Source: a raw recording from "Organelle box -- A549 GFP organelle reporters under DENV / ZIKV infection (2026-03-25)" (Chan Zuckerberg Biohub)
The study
Live A549 human lung adenocarcinoma cells, each well carrying one GFP-tagged organelle marker (NPM1, H2BC21, ACTB, SLC3A2 or G3BP1), were imaged in 3D on a spinning-disk confocal, as two uninfected replicate wells, a Dengue-virus well and a Zika-virus well. With this marker there are 17 uninfected fields (wells A4, B4), 9 Dengue (C4) and 9 Zika (D4).

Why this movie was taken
It is one uninfected control field (well A4) for comparison with the infected wells; it was not chosen for what it shows. Left: GFP-tagged SLC3A2, a plasma membrane marker, as a maximum projection that may not span the cells' whole depth; gamma 0.7, fixed contrast, brightest parts can saturate. Right: label-free phase reconstructed from brightfield, one plane. No virus was added to this well, and no channel reports infection. Four frames at 0, 6, 12 and 18 h after the first frame; filming began a few hours after virus was added to the infected wells. Scale 0.353 µm per pixel. Cells can move, divide or detach unseen between frames. Bleaching, drift and focus are uncorrected. Fields of one well may overlap and are not independent replicates.

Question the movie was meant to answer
Without virus, what do cell shape, cell number, cell arrangement and the SLC3A2 signal do over 18 h, as a baseline for the infected wells?

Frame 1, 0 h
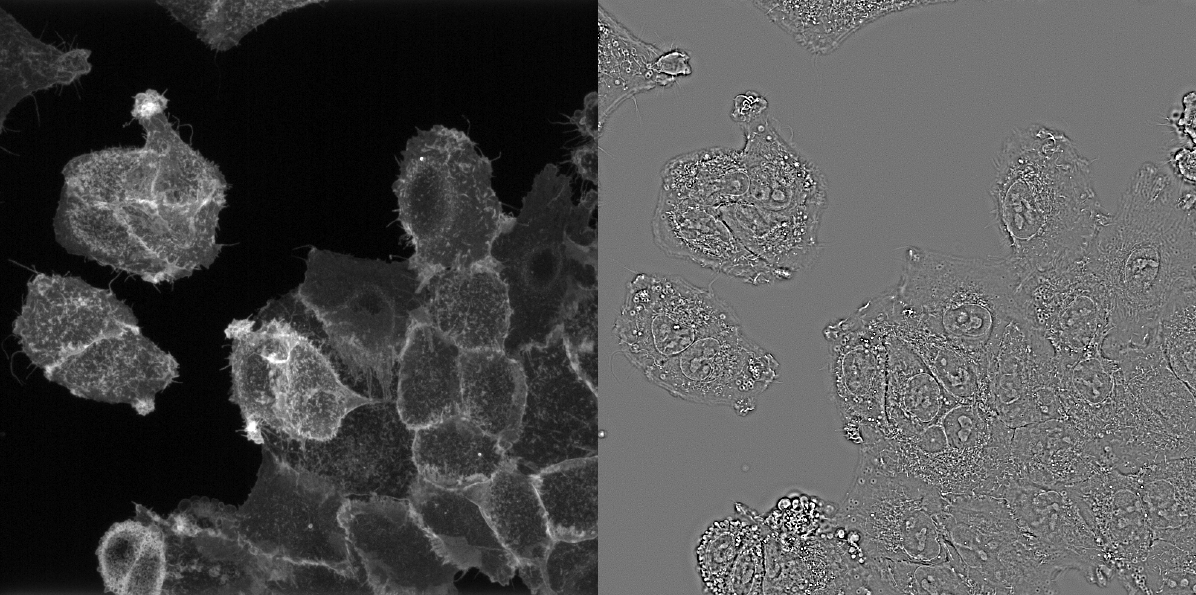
SLC3A2 (CD98hc) is a single-pass glycoprotein that partners with light chains such as LAT1 and xCT to carry amino acids across the plasma membrane, and it also binds β-integrins, linking nutrient uptake to adhesion. Its GFP tag therefore outlines these A549 cells, which are epithelial-derived, migratory and proliferative. This virus-free well asks how far growth, movement and crowding alone reshape them over 18 h.

The culture is subconfluent: a cohesive sheet borders open substrate, with a compact island of several cells and a separate pair nearby. SLC3A2 is strongest along cell-cell contacts, where two membranes lie side by side and stand partly edge-on, so brightness there need not mean recruitment. Fine puncta and short ridges across the cells are probably microvilli and small folds, while thin filopodia or retraction fibres project from free edges. The island extends a stalk ending in a ruffled, membrane-rich knob, either a protrusion or a retracting tail; one frame cannot tell. Some sheet-edge cells are flat and dim, probably from lower expression and less folded membrane. Phase shows intact nuclei with nucleoli in most cells, but a granular, vesicle-covered cluster at the sheet's lower free edge may be stressed or dying, even without virus.

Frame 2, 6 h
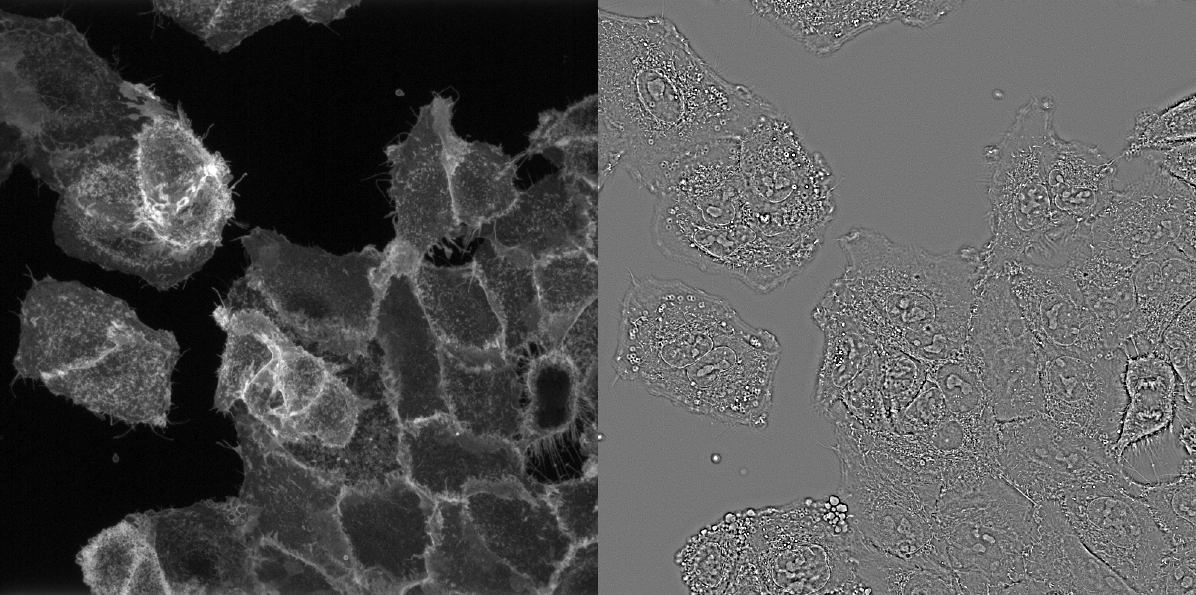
The uninfected cells are dividing, migrating and rearranging while staying attached. Within the sheet one cell is in late anaphase: two bars of condensed chromosomes lie about 11 µm apart inside a contracted, slightly waisted body, held by SLC3A2-lined retraction fibres beside a gap it has pulled open. Adherent cells generally loosen their grip on the matrix to enter mitosis (PMC10104879), and the fibres are what remains of the footprint. Its dark interior in the SLC3A2 image probably means that the projection misses its raised top, not that membrane is lacking. At the sheet's upper edge, two smaller cells with a shared border and facing nuclei occupy the place of one, probably daughters of an unseen division. Two rounded, fibre-anchored cells at the field's edge, already present at 0 h, have spread into a joined pair, as newly divided daughters would.

A dim cell has advanced from the upper left, where it had already extended a ruffled process, and now touches the island. The island's stalk is gone, presumably pulled in or reshaped on contact. SLC3A2 is brighter along the island's internal borders, probably because piled-up cells fold more membrane into the projection, though new delivery cannot be excluded. The nearby pair stays joined and has spread by nearly a fifth in area, its knob shrunk to a small tuft. The vesicle-covered cluster remains attached, with clear nuclei, which argues against advanced cell death; SLC3A2 rims many of its surface vesicles, so these are membrane-bounded blebs or vesicles.

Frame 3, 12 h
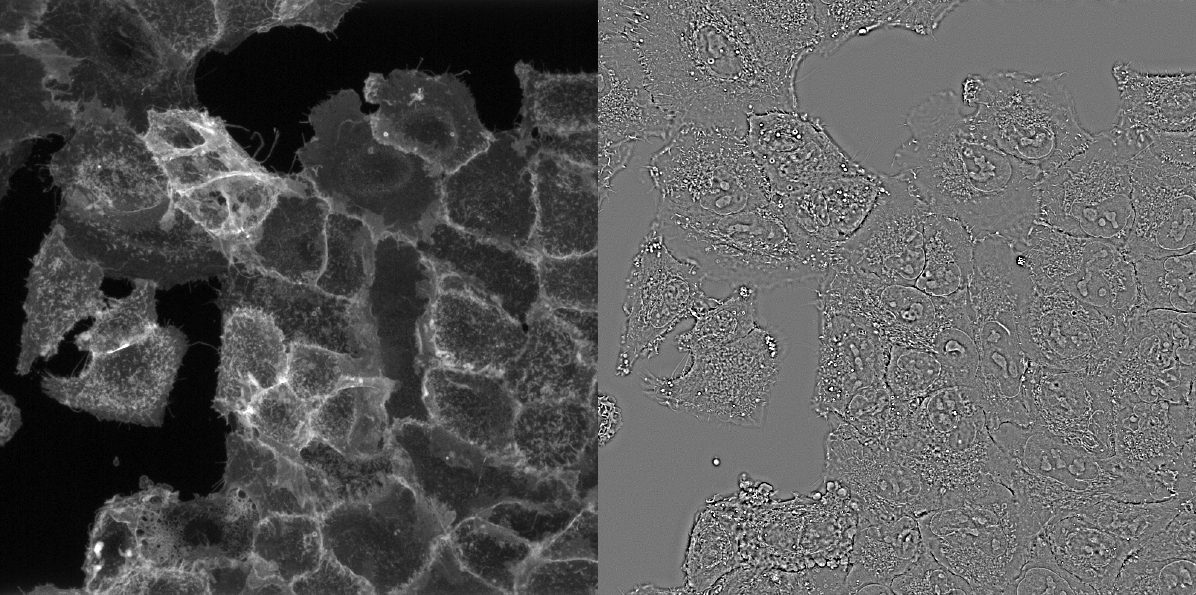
The free edges have advanced enough for the island and sheet to meet, so migration, spreading and division are turning separate groups into one continuous layer; cells now cover about 79% of the field, up from about 65% at 6 h. Strongly SLC3A2-labelled island cells and a dim, spread neighbour now reach the sheet across the former gap, and broad, flat cells fill more of the upper left. Two cells with a straight shared border and closely facing nuclei occupy the dim sheet-edge cell's place and are as dim as it was, so they are probably its daughters. The similarly dim, spread cell at the upper edge has a facing partner, and these two are more likely the earlier upper-edge pair, moved forward.

The anaphase cell and its retraction fibres are gone. Two flat cells fill that site and meet at a border lying where its division plane was, which fits completed cytokinesis and respreading, although the division was not followed through. The nearby pair has pulled into three lobes or cells around gaps, still connected, suggesting traction against adhesions, perhaps after a division.

The vesicle-covered cluster now looks rougher, with a netlike surface, membrane-poor holes and, in its outermost cell, intense SLC3A2 patches. Stress or early degeneration is plausible, but nuclear outlines can still be traced and the cells remain attached, so death is not established.

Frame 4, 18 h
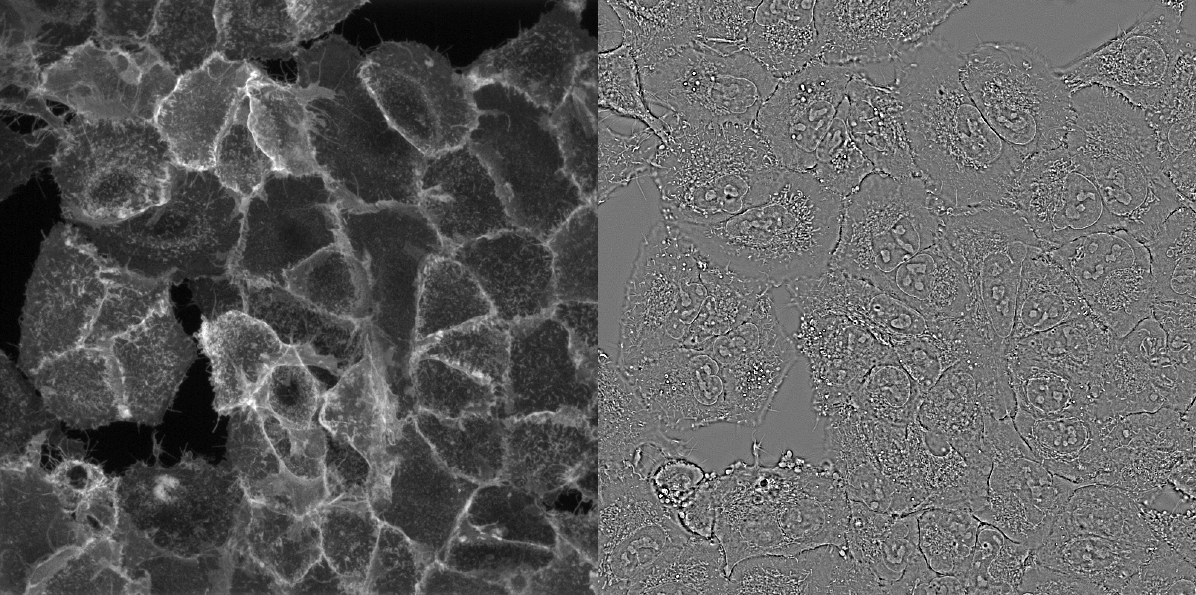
The uninfected cells have nearly closed their layer: covered area has risen to about 93%, leaving small gaps. About 50 nuclei are now in view against about 32 at 0 h. Number and covered area have grown by similar proportions, so average crowding has not increased; cells have been added as fast as the layer spread. A549 cells elsewhere divide about every 21 h (PMC4964947), so division could supply most of this gain, but cells also entered from outside the field. Small, polygonal cells now sit among broad, flat ones.

The bright, folded island cells appear to have flattened into three cells with modestly dimmer surfaces and SLC3A2-rich borders. Signal across the cells as a whole has not fallen, which argues against bleaching or general focus loss and favours unfolding of piled-up membrane, although a local change in expression is not excluded. The three-lobed group has sealed its gaps and now shows about four cells, so its retraction was temporary, and a division or an arrival is possible.

At the lower edge, the most intense patches are gone. A broad cell with two nuclear outlines and surface vesicles carries one diffuse SLC3A2 patch over a group of vacuole-like bodies, and sits beside a small rounded one. Widespread degeneration looks unlikely; the rounded cell may be dying or dividing. Without virus, then, proliferation, spreading and changing contacts alone substantially reshape cells and redistribute SLC3A2 signal.

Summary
SLC3A2 helps carry amino acids across the plasma membrane and links to integrins. Here its tag mainly reports membrane outline, folding and contacts in motile, adherent A549 cells.

At 0 h, a cohesive sheet, an island and a pair were separated by open substrate. By 6 h, a neighbour had reached the island, whose stalk was gone, and one sheet cell was caught in late anaphase, with two chromosome sets and retraction fibres. By 12 h, two flat cells met across its former division plane, and island and sheet had joined, while the pair's site held a three-lobed group pulled open around gaps. By 18 h, that group had resealed, the island's bright folded cells had apparently flattened, and the layer was nearly continuous. Migration, spreading and division filled the space.

The vesicle-covered lower-edge cells looked roughest at 12 h, with nuclei still traceable. At 18 h a broad cell with two nuclear outlines and a small rounded one lay there, and a diffuse SLC3A2 patch remained on the broad cell.

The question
The movie answers partly. Without virus, cells cover about 55, 65, 79 and 93% of the field at 0, 6, 12 and 18 h, and nuclei in view rise from about 32 to about 50 (hand counts, a few either way). Covered area and number rise together, so average density within the layer stays roughly constant. Division clearly occurs, but its share cannot be separated from immigration. Cell groups merge between 0 and 12 h and form a near-continuous layer by 18 h, with polygonal cells and broad, flat ones. SLC3A2 stays at the cell surface and contacts throughout, and its median level over the cells is steady to slightly higher (about 9%), so no bleaching loss is evident. Local brightness follows folding and overlap at 6 and 12 h and eases in the island at 18 h. Rounding, retraction fibres, gaps and surface vesicles all occur without virus. Two other virus-free fields also filled in, from 53 to 78% in this well and from 31 to 63% in the second well, so baseline spreading depends on starting density; one field cannot define the normal range.

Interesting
1. Smooth, dim cells sit beside brighter, punctate neighbours in every frame, including an elongated one within the sheet from 6 h. They may carry less tagged SLC3A2, or fewer microvilli. Two probable daughters at 12 h were both as dim as their presumed mother, which would fit an inherited level. The difference is clear, its cause uncertain. Co-imaging a general membrane dye and sorting dim from bright cells would separate these.

2. A compact, bright cluster persists at the sheet's left edge throughout, whereas the island's bright cells flatten once joined to neighbours. Some cells may stay piled because their mutual adhesion outweighs spreading. This is moderately likely, but I cannot track each cell. Full z-stacks at short intervals, with E-cadherin or integrin perturbation, would test it.

3. Vesicle-covered cells persist at the lower free edge, with membrane-poor holes at 12 h. Many surface vesicles are rimmed by SLC3A2, which favours plasma-membrane blebs or other membrane-bounded vesicles over lipid droplets. Whether they reflect stress or early death is unknown. Annexin V and an endocytic tracer, imaged more often, could distinguish these and guard against mistaking this for viral damage.

